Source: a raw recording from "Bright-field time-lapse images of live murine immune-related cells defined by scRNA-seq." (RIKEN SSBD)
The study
Single live mouse cells were filmed without labels, then isolated by an automated cell picker and profiled by single-cell RNA sequencing, which gave each cell its type. One set covers three lines (T cell, leukemia, hematopoietic progenitor), the other primary blood mononuclear cells.

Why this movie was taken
It is one of many recordings pairing a cell's bright-field appearance over time with its sequencing-defined type. This cell was assigned to the T cell line; the three lines were imaged as a mixture (inferred from the file name). No treatment or control is recorded; medium, temperature and substrate are unknown. Greyscale transmitted light, Nikon Ti2-E inverted microscope, 20x objective, one focal plane; brightness is optical contrast and depends on focus, not a reporter. 30 frames, 1 min apart, 0 to 29 min. The field is a 32 x 32 µm crop, apparently re-centred on the cell in each frame (inferred), so travel across the dish cannot be read. Frames were enlarged 4x (0.08 µm per pixel as shown; original 0.32 µm), with fixed contrast and no averaging or dropped frames. The movie was not chosen for any event and may be uneventful.

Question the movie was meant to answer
What do this cell's outline, size and internal bright-field texture look like over 29 min, and do they change?

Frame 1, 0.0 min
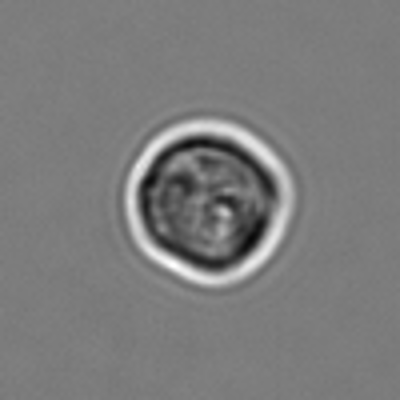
This is a single mouse cell that sequencing assigned to a T cell line. Lymphoid lines like this usually grow in suspension, where a thin actomyosin cortex under the plasma membrane pulls the cell toward a sphere. Inside, a large nucleus typically leaves only a narrow band of cytoplasm for mitochondria, vesicles and the centrosome. Cortical tension, local actin assembly and membrane-cortex attachment set the outline, so blebs, ruffles or a polarised uropod would show a change in that balance. The recording asks how much shape, size and internal texture vary over half an hour in a cell whose transcriptome is then read.

At the start the cell is rounded and intact, with no lamellipodium, uropod, bleb or cleavage furrow. It is roughly 11 to 12 µm across, plausible for a cycling lymphoid line and larger than a typical resting T cell. Its outline is slightly angular, with flatter stretches between blunt corners, so cortical tension or protrusive activity is probably uneven around the edge. The continuous refractile rim and textured interior favour a living cell. One compact refractile body, perhaps a vesicle, lipid droplet or nucleolus, sits off-centre, but without a label neither it nor the nuclear border can be identified securely.

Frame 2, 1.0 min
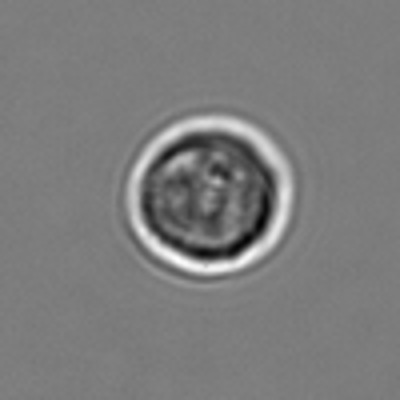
The cell draws its outline closer to a circle within one minute, as expected if cortical actomyosin tension is evening out local bulges. The blunt corners seen at the start have softened, most clearly at the lower pole, which has pulled in by roughly half a micrometre. A slight angle remains on one flank. This small remodelling makes no bleb or leading edge, and a modest roll or focus shift could produce part of it, so it does not show a loss of volume.

The interior rearranges more than the outline. A compact refractile body now lies about 2 µm closer to the upper edge; if it is the same one, that is too far for a nucleolus drifting inside a stationary nucleus. Much of the surrounding texture changes too, while a darker patch on the opposite side stays roughly in place. Cell or nuclear rolling, or organelle movement along microtubules, could explain this, and one focal plane cannot separate them.

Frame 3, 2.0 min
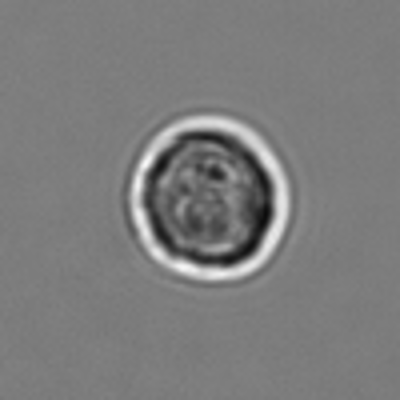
The cell is still changing shape without getting bigger or smaller: it narrows by about 0.4 µm along one axis and lengthens by about 0.6 µm across it, so its projected area stays nearly the same. Most of the lengthening is at the upper pole, with a slight bulge at the lower one, and a flatter stretch appears along the upper flank. The rounding at 1 min was therefore probably one swing in a fluctuating outline, not steady relaxation toward a circle. Small shifts in cortical actomyosin tension could do this at constant volume, but so could a slightly oblong cell turning. No bleb or leading edge forms.

Inside, a compact dark body near the upper edge shifts by only about half a micrometre anticlockwise, although its bright neighbour has faded, and the wider texture fits best with the same small turn of about 10°. The bright patch beside the upper cortex is gone, and a thin bright arc now lies just inside the lower pole. A large in-plane rotation in this minute is therefore unlikely. Organelle rearrangement, tilting or a small height change remain possible.

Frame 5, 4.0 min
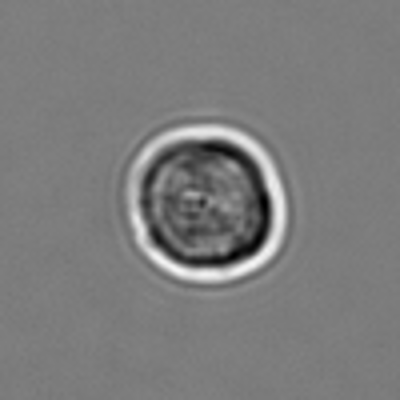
The cell moves contents between its edge and centre while its outline keeps fluctuating. A compact dark body about 2 µm from the centre at 2 min lies roughly halfway in at 3 min and almost at the centre by 4 min, if it is the same body. Its distance from the centre shrinks, which in-plane rotation about that centre cannot do. Slow or intermittent transport toward the centrosome is possible, but so is rolling of the cell or nucleus. The body changes from a paired dark spot with bright flanks to a smaller dot beside a bright streak, and much of the surrounding texture changes too, so rolling or a height change probably contributes.

The cell also loses its elongation, shortening by about 0.6 µm along its long axis with little change in width. A shallow dent appears on the lower flank at 4 min, perhaps local cortical contraction. The slight fall in projected area does not establish volume loss, and the continuous rim gives no sign of blebbing or division.

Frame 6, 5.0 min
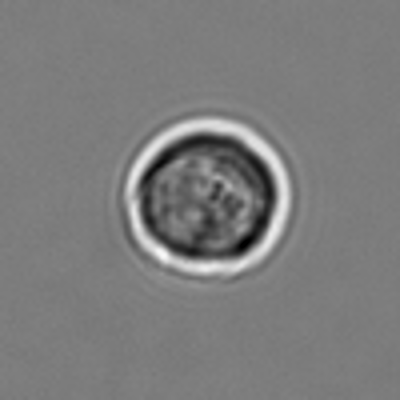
The cell's contents reorganise again within a minute, and the pattern now favours rolling, or turnover through the focal plane, over steady transport inward. The small dark dot near the centre at 4 min is replaced by a paired dark body about 1 µm off-centre, with a cluster of dark granules reaching about 2 µm out and bright flanks on their outer side. The bright streak beside the old dot is gone, and a new dark patch lies toward the lower pole. These granules could be vesicles, mitochondria or nucleolar material. Because texture changes almost everywhere, individual bodies cannot be matched securely, which weakens the centrosome-directed transport suggested at 4 min.

The outline swings back toward an oval, about half a micrometre wider with little change in height. The dent on the lower flank has softened, while a flatter stretch appears on the opposite upper flank. Shifting cortical tension or a turning, slightly irregular cell could each do this. The small gain in projected area is within earlier fluctuations, so it is not evidence of swelling.

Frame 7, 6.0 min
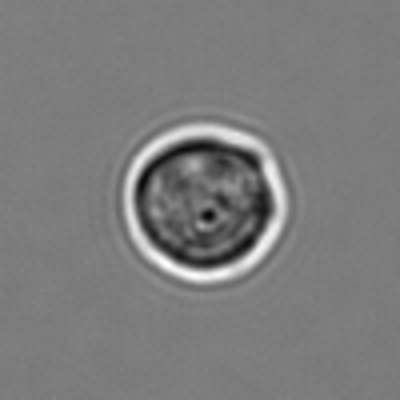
The cell deforms its edge locally while its overall size stays about the same. The flattened upper flank now has a distinct blunt corner, and between it and a second corner on the side the edge is straight to slightly hollow for about 4 µm. Meanwhile the lower flank has smoothed and bulged outward. A locally contracting cortical patch between two less-tensed points could produce this, as could small actin-based ridges at the corners; a facet turned into profile by rolling remains possible. The continuous rim shows no rounded bleb or leading edge.

Inside, the granule cluster has dispersed or left the focal plane. A single compact dark body, about 1 µm across, now stands out about 1 µm below the centre, with a fainter one close to where the paired body was. The prominent body is probably a vesicle, lipid droplet or nucleolus. Its sharp contrast may reflect focus, so it need not be newly formed. The fainter body may be what remains of the pair, which would argue against a complete turnover of the contents this minute.

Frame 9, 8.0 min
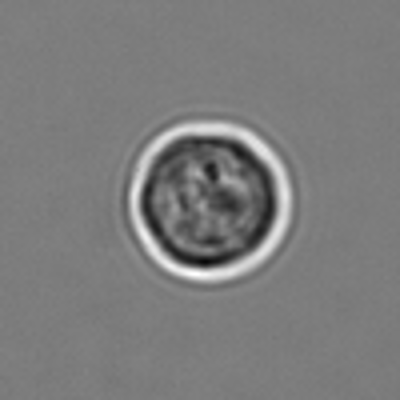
The cell relaxes the sharp deformation seen at 6 min and returns to a nearly circular outline of about the same size. The corner is gone by 7 min, when the cell is briefly a little taller than wide. By 8 min its axes are nearly equal, with a shallow facet on the upper flank. A short-lived imbalance in cortical tension, or withdrawal of a small actin ridge, could explain such fast recovery, though the corner may also have turned out of profile.

Inside, the single prominent body gives way at 7 min to two compact bodies about 2 µm apart near the centre, then at 8 min to one elongated body over 2 µm above it. These may be the same vesicles or droplets moving closer together, but the matching is insecure. Between 7 and 8 min, a diffuse dark patch beside the centre and another near the lower pole stay within about half a micrometre of their places. That argues against a large whole-cell roll in that minute and favours local organelle movement, perhaps with small focus changes.

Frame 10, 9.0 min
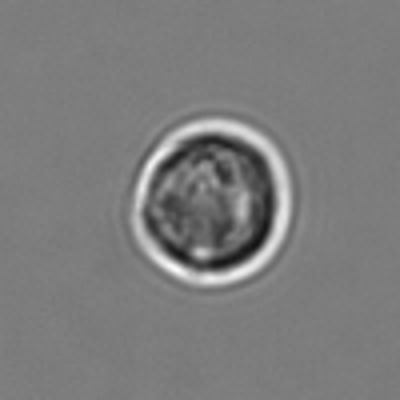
The cell loses its near-circular form within a minute, as tension or support at its edge becomes uneven again. A blunt corner now projects on the side flank, with straighter edges running from it toward the upper and lower poles, while the opposite side stays smoothly curved. The cell is about half a micrometre taller and about 0.2 µm narrower, so there is little sign of a size change. The corner, on a different flank from the one at 6 min, could be a small actin-supported ridge or a point between two contracting cortical patches. The rim also thins along the flat flank, so tilting may contribute.

Inside, the elongated dark body now lies about 1 µm to the side at the same distance from the centre, if it is the same one, a clockwise swing of about 20°. The rest of the central texture also fits best with a clockwise turn, of about 30°, and does not fit an unturned cell. The contents have therefore probably begun to turn. The match is imperfect: the dark patches beside the centre and near the lower pole are no longer recognisable, and a bright spot lies inside that pole, so tilt or refocusing is likely as well.

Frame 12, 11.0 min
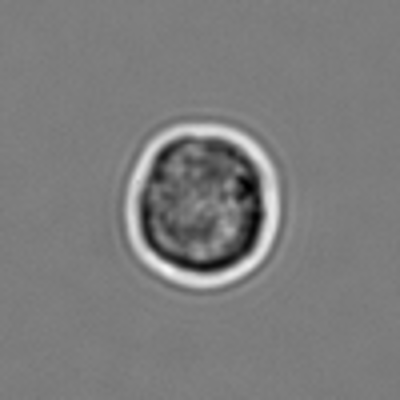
The cell carries part of its contents around its centre in one consistent direction. If it is the same structure at each step, the elongated dark body moves clockwise by about 20° per minute, from upper to side cytoplasm. It also compacts and shifts outward, by about 1 µm in the first minute and about half a micrometre more in the second, ending against the side cortex. A bright patch nearby swings the same way, by about 15 to 20° per minute, at roughly constant radius. The turn is secure only in the second minute, when the texture across the cell fits a clockwise turn of about 20°. In the first minute the contents as a whole show no single angle, so the body's early movement may be local. The outward drift and the fading, non-following bright spot at the lower pole suggest added tilt, focus change or organelle movement.

The side corner softens by 10 min while the opposite flank flattens. By 11 min the upper pole has flattened and shallow dents mark the upper edge, probably from shifting cortical tension, with turning contributing. The cell also narrows by about half a micrometre, mostly in the first minute, with almost no loss of height, so it becomes clearly oblong. Its continuous rim shows no bleb or cleavage furrow.

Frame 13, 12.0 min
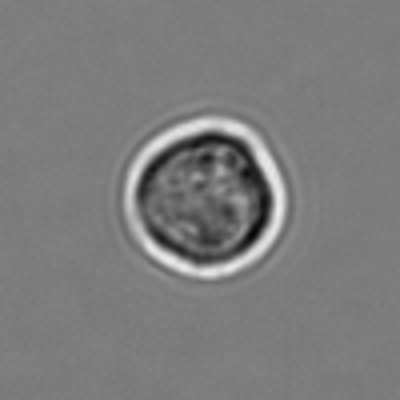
The cell's contents probably swing back, undoing the clockwise turn of the previous minute. The bright patch on the side returns anticlockwise by about 40° at a constant distance from the centre, and the texture across the cell fits an anticlockwise turn of about 35° but not an unturned cell. The large dark body by the side cortex is gone, and compact bodies now lie beneath the upper cortex, roughly where such a turn would carry it. The fit is only a little better than chance and the body has changed form, so tilting or refocusing, or splitting of a vesicle cluster, also remains possible. A reversal would suit a weakly held cell rocking in place better than one spinning steadily.

The outline shifts from a taller shape to one nearly as wide as it is tall, but by becoming angular instead of rounding up. The cell widens by at least 0.6 µm and shortens slightly at most. A blunt shoulder now projects on the upper flank, with a straight to faintly hollow edge running from it toward the side, and the lower flank has flattened. Uneven cortical contraction could pull these edges straight, as could the turn bringing other facets into profile. The continuous rim shows no bleb or leading edge, and the gain in width does not establish swelling.

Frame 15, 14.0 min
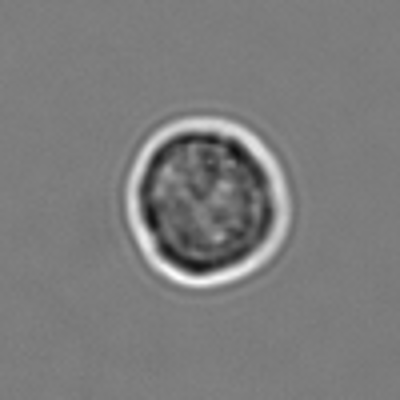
The cell goes through another cycle of edge remodelling: the upper shoulder seen at 12 min smooths out by 13 min, when the cell is narrower by about 0.4 µm, and by 14 min the lower pole has drawn out into a blunt point. Straight flanks lead to that point, one slightly hollow, as if cortical tension were pulling in on either side of it; a facet turning into profile remains possible. At 14 min the cell is about half a micrometre taller and about 0.4 µm wider than a minute before, so its projected area jumps by 7 to 9%, well beyond earlier minute-to-minute changes. A spherical cell would need over 10% more volume in a minute to do this, so a slight flattening or a focus change is likelier; the halo also broadens. No bleb or leading edge forms.

Inside, a compact body beneath the upper cortex stays within about half a micrometre of its place. It becomes strikingly dark at 13 min, then fades to small dark spots around a bright dot. If it is the same vesicle or droplet, its steady position argues against a large in-plane turn, and its changing contrast probably reflects a small shift along the optical axis.

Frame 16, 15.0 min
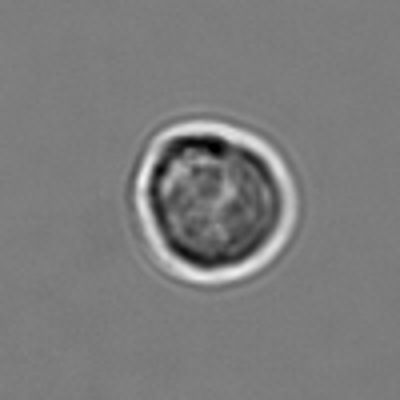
The cell moves its bulge from one pole to the other while much of its interior stays in place, which favours local cortical remodelling over whole-cell rolling this minute. The lower point blunts and the hollow flank beside it straightens, while a blunt shoulder pushes out at the upper pole, next to a flatter, faintly dented edge. Uneven cortical contraction could squeeze cytoplasm from one side to the other. The side and central bright patches hold to within about half a micrometre. The cell is about half a micrometre shorter and slightly narrower, undoing the gain at 14 min, so that was fluctuation or focus, not growth.

A broad dark crescent now lies under the upper shoulder, where one lay inside the lower point before. It may be organelle-poor cytoplasm between cortex and nucleus, although edge optics contribute. A very dark body ends the crescent beside the dent. If it is the compact body tracked earlier, it has moved over 1 µm outward, but a thickened edge shadow could look the same.

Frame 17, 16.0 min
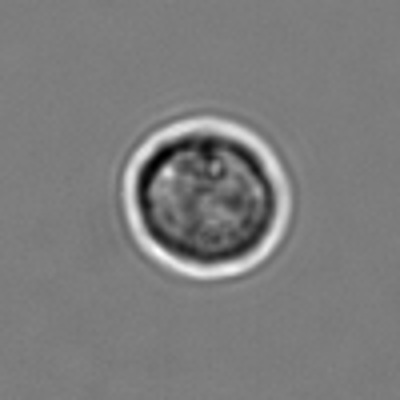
The cell fills out sideways as its uneven edge relaxes, returning to a rounder but still faintly angular outline. It widens by about half a micrometre with little change in height. The upper shoulder spreads into the side flank, the straight lower flank beneath it bows outward, and the dent on the opposite upper edge softens. Easing cortical tension could let cytoplasm refill these flanks, though a slight tilt could add width. A blunt peak and a shallow hollow remain along the upper edge, with no bleb or leading edge.

The very dark body under the upper cortex keeps its place to within about half a micrometre although the neighbouring dent has softened, which fits a vesicle or droplet. It still merges with the dark edge band beside the remaining hollow, however, so an edge shadow is not excluded. Just inside it, a dark ring about 1.5 µm across with a bright centre comes into view, probably another vesicle or droplet, or one brought into focus. The bright side patch also holds its position, so large in-plane rotation is unlikely, but much of the finer texture changes.

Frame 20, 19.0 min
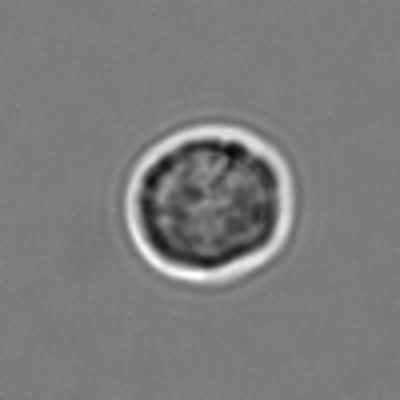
The cell rounds up and then crumples its edge again at nearly constant size, so cortical tension probably remains unsettled. It is a smooth, slightly wide oval at 17 min and almost circular at 18 min. By 19 min the lower flank is drawn in to a straight, faintly hollow edge and the upper flank is dented. Local contraction could do this within a minute; rolling could also bring these facets into profile. No bleb or leading edge forms.

The contents turn slightly anticlockwise by 17 min, by about 15° across the cell, and may swing part of the way back by 18 min, though that match is weak. Through both steps the ringed body beneath the upper cortex moves no more than about 0.8 µm, while its centre turns from bright to dark and back to bright. A refractile vesicle or droplet shifting through focus would look like this. At 19 min it is no longer recognisable, and the texture no longer matches the minute before at any angle, so tilt or refocusing is likely. A very dark body now lies at the dent, with a dark streak about 2.5 µm long running inward, perhaps aligned vesicles, a mitochondrion or a membrane fold. Because darkness and dent coincide, as at 15 min, an edge shadow may contribute.

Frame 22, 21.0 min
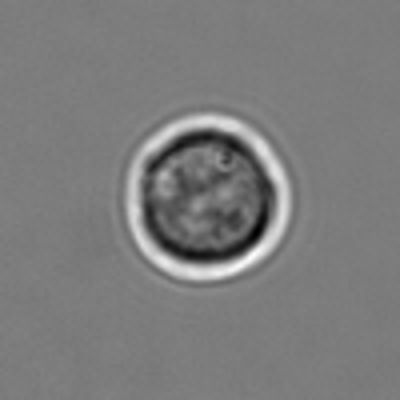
The cell refills its crumpled edges and rounds up again. By 20 min the drawn-in lower flank has pushed out to a nearly straight edge and the cell is about 0.6 µm taller, with no matching loss of width. By 21 min that flank is smoothly curved, as if local cortical contraction had eased. The upper dent has narrowed to a notch at 20 min and gone by 21 min, leaving straight facets on both upper flanks. The broader rim at both times points to a focus change, so the added height does not establish swelling.

At 20 min a body with a bright centre lies just beneath the dark notch, so edge shadow and organelle can now be told apart. By 21 min the contents turn clockwise by roughly 20°: that body, now a small bright ring with a dark centre, shifts about 1 µm clockwise and inward, the bright side patch opposite moves the same way, and the finer texture follows. Rotation shared by opposite sides points to the whole interior, or the whole cell, turning rather than one vesicle being transported. The body is probably the vesicle or droplet seen until 18 min, perhaps masked by the dent at 19 min. Its changed contrast and inward shift suggest some tilt as well.

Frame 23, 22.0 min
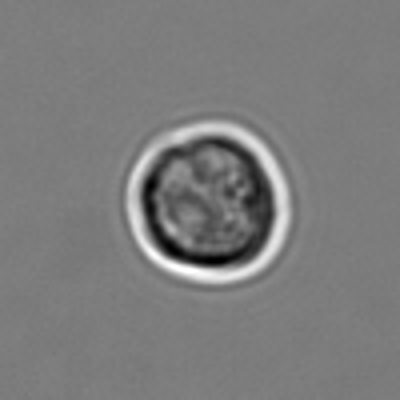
The cell turns a different part of its interior into focus within a minute, and its organelles now look unevenly packed. Several dark granules with bright flanks gather in the side cytoplasm, while the opposite half is smoother, with a broad dark band curving around a paler patch. Vesicles and mitochondria crowded beside an off-centre nucleus would look like this in a lymphoid cell, but no nuclear border can be traced. The small ringed body beneath the upper cortex is gone. If it belongs to the granule cluster, it has moved clockwise by about 2 µm. The side bright patch, a landmark through 21 min, is also lost or much faded, and the texture fits that of the previous minute at no in-plane angle, so rolling or tilting is more likely than vesicle transport alone.

The outline is uneven again: the upper flank carries a shallow dent and the lower flank flattens beside a rounder bulge, consistent with renewed local cortical contraction or turning. The cell is about 0.3 µm shorter and hardly changed in width, giving back about half of the height gained by 20 min, with no bleb or leading edge.

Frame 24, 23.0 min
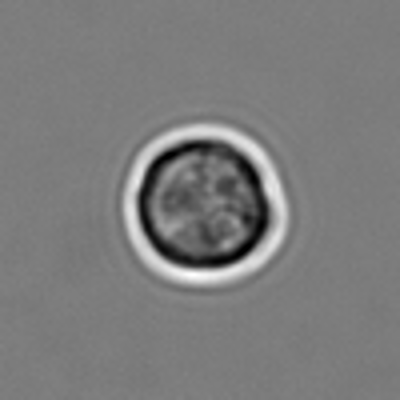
The cell shifts its deformation to a new part of the edge without a clear change in size. The upper dent fills and the flattened lower flank rounds out, while a blunt corner forms on the side flank beside the granule-rich cytoplasm, with a faintly hollow edge above it and a straighter one below. Local cortical contraction on either side of the corner could produce this, or a small actin-supported ridge; a facet turning into profile is also possible. It is too shallow to call a uropod or leading edge.

Inside, the granule cluster is replaced by a smooth dark body about 1 µm across, roughly 0.7 µm away, perhaps a nucleolus or the same granules out of focus. A darker granule near the side cortex may have moved over 1 µm clockwise, yet the diffuse dark patch in the opposite half holds to within about half a micrometre. Rigid in-plane rotation therefore does not fit; tilting, refocusing or local organelle movement fits better, and the more even edge contrast favours some tilt or refocusing.

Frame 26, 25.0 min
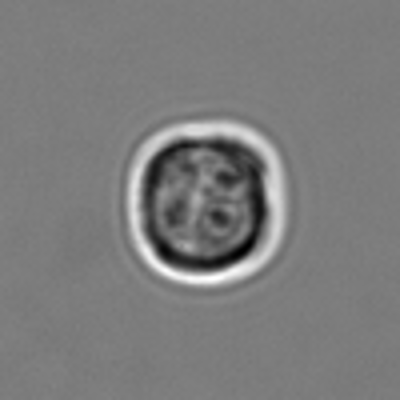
The cell squares off over these two minutes, its edge tension now distributed differently. The side corner is gone by 24 min, replaced by a blunt shoulder on the upper flank between two straighter edges. By 25 min the side flanks run nearly parallel and the upper edge is faintly dented. The cell narrows by about 0.6 µm and lengthens by about 0.4 µm, so it changes shape more than size. Cortical contraction or turning could cause this. The shoulder's edge also becomes finely doubled, perhaps a small membrane fold or tilt.

Inside, most of the contents stay put to 24 min, although a compact body near the side cortex, if matched correctly, shifts about 1 µm clockwise on its own. By 25 min the contents swing anticlockwise by about 30 to 40°: that body, the dark patch opposite and a bright patch near the lower flank all turn by about that much, each at nearly constant distance from the centre. Turning of the whole interior, or of the cell, explains this better than separate vesicle transport. A body below the centre does not follow, holding its place while sharpening into a dark spot with a pale surround, so tilt, refocusing or a different body coming into view contributes. The three dark bodies could be nucleoli or vesicles.

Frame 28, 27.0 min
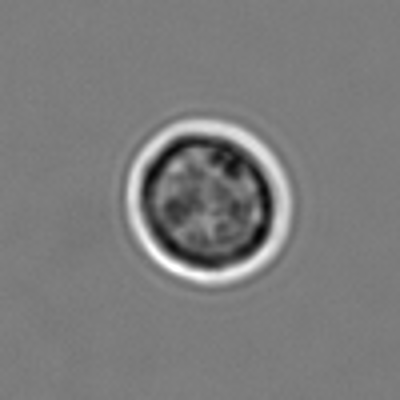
The cell eases out of its squared shape mostly in the first minute, widening by about 0.5 µm with little change in height. At 26 min a blunt corner briefly projects on the side flank, where fine doubled edges now lie about 30° clockwise of those on the earlier shoulder. By 27 min the corner and doubling have gone, leaving a rounder outline with straighter upper flanks. A shallow membrane fold or actin ridge relaxing would fit, as would a facet tilting out of profile; no bleb or leading edge forms.

Inside, the contents nearly stop turning. If matched correctly, the upper dark body and the opposite dark patch move roughly 5 to 10° anticlockwise by 26 min and swing back by 27 min, but the wider texture fits almost no turn in either minute. The edge feature's apparent shift is therefore more likely local reshaping than rotation of the whole cell. The upper body also ends about 0.7 µm farther outward as a darker, lobed cluster beneath the cortex, more like vesicles than a nucleolus. The sharp body below the centre is lost, so tilt or refocusing still contributes.

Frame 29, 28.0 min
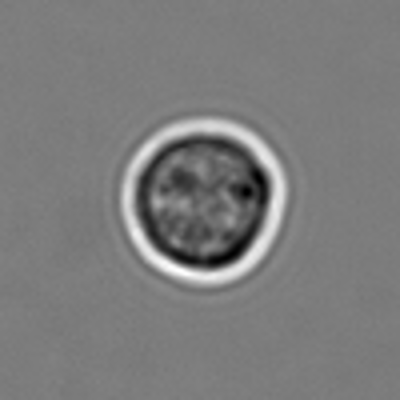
The cell's contents turn clockwise by about 50° in one minute, the largest well-matched rotation so far. The dark cluster beneath the upper cortex reaches the side cytoplasm and the diffuse patch opposite it swings by a similar angle, each at nearly constant distance from the centre, if matched correctly. Fainter dark texture near the lower pole fits the same turn. Shared rotation on both sides points to the whole cell, or its nucleus and cytoplasm together, spinning, rather than separate vesicle transport. It runs against the anticlockwise swing at 25 min, so the contents rock back and forth instead of spinning one way. A weakly attached cell could be turned by fluid movement or its own changing cortex.

The outline does not simply follow. A blunt corner forms beside the dark body, with a flat upper flank and a straighter lower one, so the cortex probably reshapes as the contents turn. The cluster compacts into one body with a fainter inward extension, suggesting some tilt or local rearrangement. Size barely changes, and no bleb appears.

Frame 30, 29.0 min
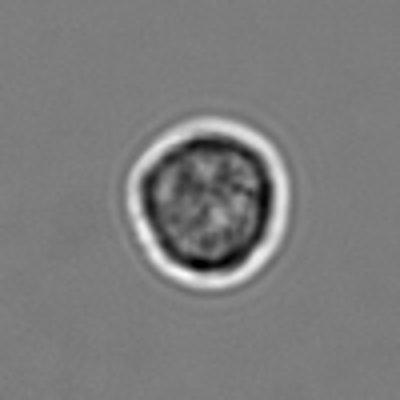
The cell stops the turn seen at 28 min but keeps reshaping its edge. The dark body near the side cortex and its inward extension hold their places to within about 0.3 µm, now as two small spots, and the diffuse patch opposite stays roughly in position while breaking into finer texture. The body's sharp loss of contrast probably means a slight tilt or focus change, though a vesicle cluster loosening is possible.

The corner beside that body smooths out, while a blunt corner forms on the opposite upper flank between two straighter edges and a shallow dent marks the lower flank. With the landmarks nearly still, in-plane turning cannot carry the corner across, so local cortical contraction is the better explanation, with tilt possible. The cell narrows by about 0.2 µm and lengthens by about 0.3 µm at unchanged area, within earlier fluctuations.

Over 29 min the cell stays intact and near its starting size, with an unsettled outline and shifting texture but no visible division, sustained polarity or blebbing.

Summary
A suspended lymphoid cell is usually held near-spherical by a contractile actomyosin cortex, with a large nucleus and organelles packed inside. This cell, assigned to a T cell line, stayed rounded, intact and roughly 11 to 12 µm across for 29 min, but its outline never settled. It alternated between rounder shapes (8, 18, 21 min) and angular ones: a sharp corner at 6 min, an oblong form at 10 to 11 min, a drawn-out lower point at 14 min, crumpled flanks at 19 min, a squared form at 25 min and new corners at 28 and 29 min. Most of these eased within one or two minutes. The edge also reshaped when the contents stayed in place (15, 29 min), which favours local cortical contraction and relaxation, with turning facets contributing at other times.

The contents rearranged more than the edge, and they seem to rock. They turned clockwise by about 20° at 11 and 21 min and 50° at 28 min, and anticlockwise by about 15° at 17 min, probably 35° at 12 min and 30 to 40° at 25 min. They held fairly steady at 15 to 16, 23 to 24 and 29 min, and could not be matched at 19 and 22 min. Rolling, tilt and organelle movement probably combine.

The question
The movie answers this partly. Outline and approximate size are read well: the cell is a slightly angular near-circle whose axes fluctuate by about half a micrometre. Projected area jumped by 7 to 9% at 14 min and fell back within a minute. Later the halo broadened, and the area within its outer edge was about 5% larger in the last ten minutes than at 4 to 13 min, but the area inside the rim rose only about 2%. Another T cell on the same plate shows a similar late broadening, so focus drift may explain part of it, and small growth is not established. No division, bleb, leading edge or lasting polarity appears. Texture changes almost every minute: one prominent dark body at 6 min, fine mottling at 14 and 29 min, and granules crowded to one side at 22 min. Part of that change fits in-plane turning; the rest is unresolved, because one unlabelled plane each minute cannot separate tilt and focus from organelle transport.

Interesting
1. Corners and facets come and go on different flanks (6, 9, 14, 23, 28, 29 min). The cortex may contract in short, shifting patches. In suspended fibroblasts, myosin II forces deform the rounded cell at 0.1 to 10 Hz (PMC4275901), so frames a minute apart may miss faster shape changes. The shape changes are fairly certain, their cause only moderately so. Imaging membrane and F-actin in 3D every few seconds, with and without myosin II or Arp2/3 inhibition, would separate contraction, actin ridges and rolling.

2. The contents may turn in short bursts that reverse direction (clockwise at 11, 21 and 28 min, anticlockwise at 17 and 25 min, probably also at 12 min) while the edge reshapes. The cell may rock because it is weakly attached, or its interior may turn within the cortex. Confidence is moderate for 11, 17, 21 and 28 min and lower for 12 and 25 min. Surface beads with a nuclear dye would tell these apart; fixed cells would control for fluid movement.

3. A refractile body beneath the upper cortex, if matched correctly, persists from about 13 to 21 min while changing contrast. It could be a vesicle or lipid droplet held near the cortex. Identity is uncertain. Z-stacks with lipid-droplet and lysosome dyes would test this.

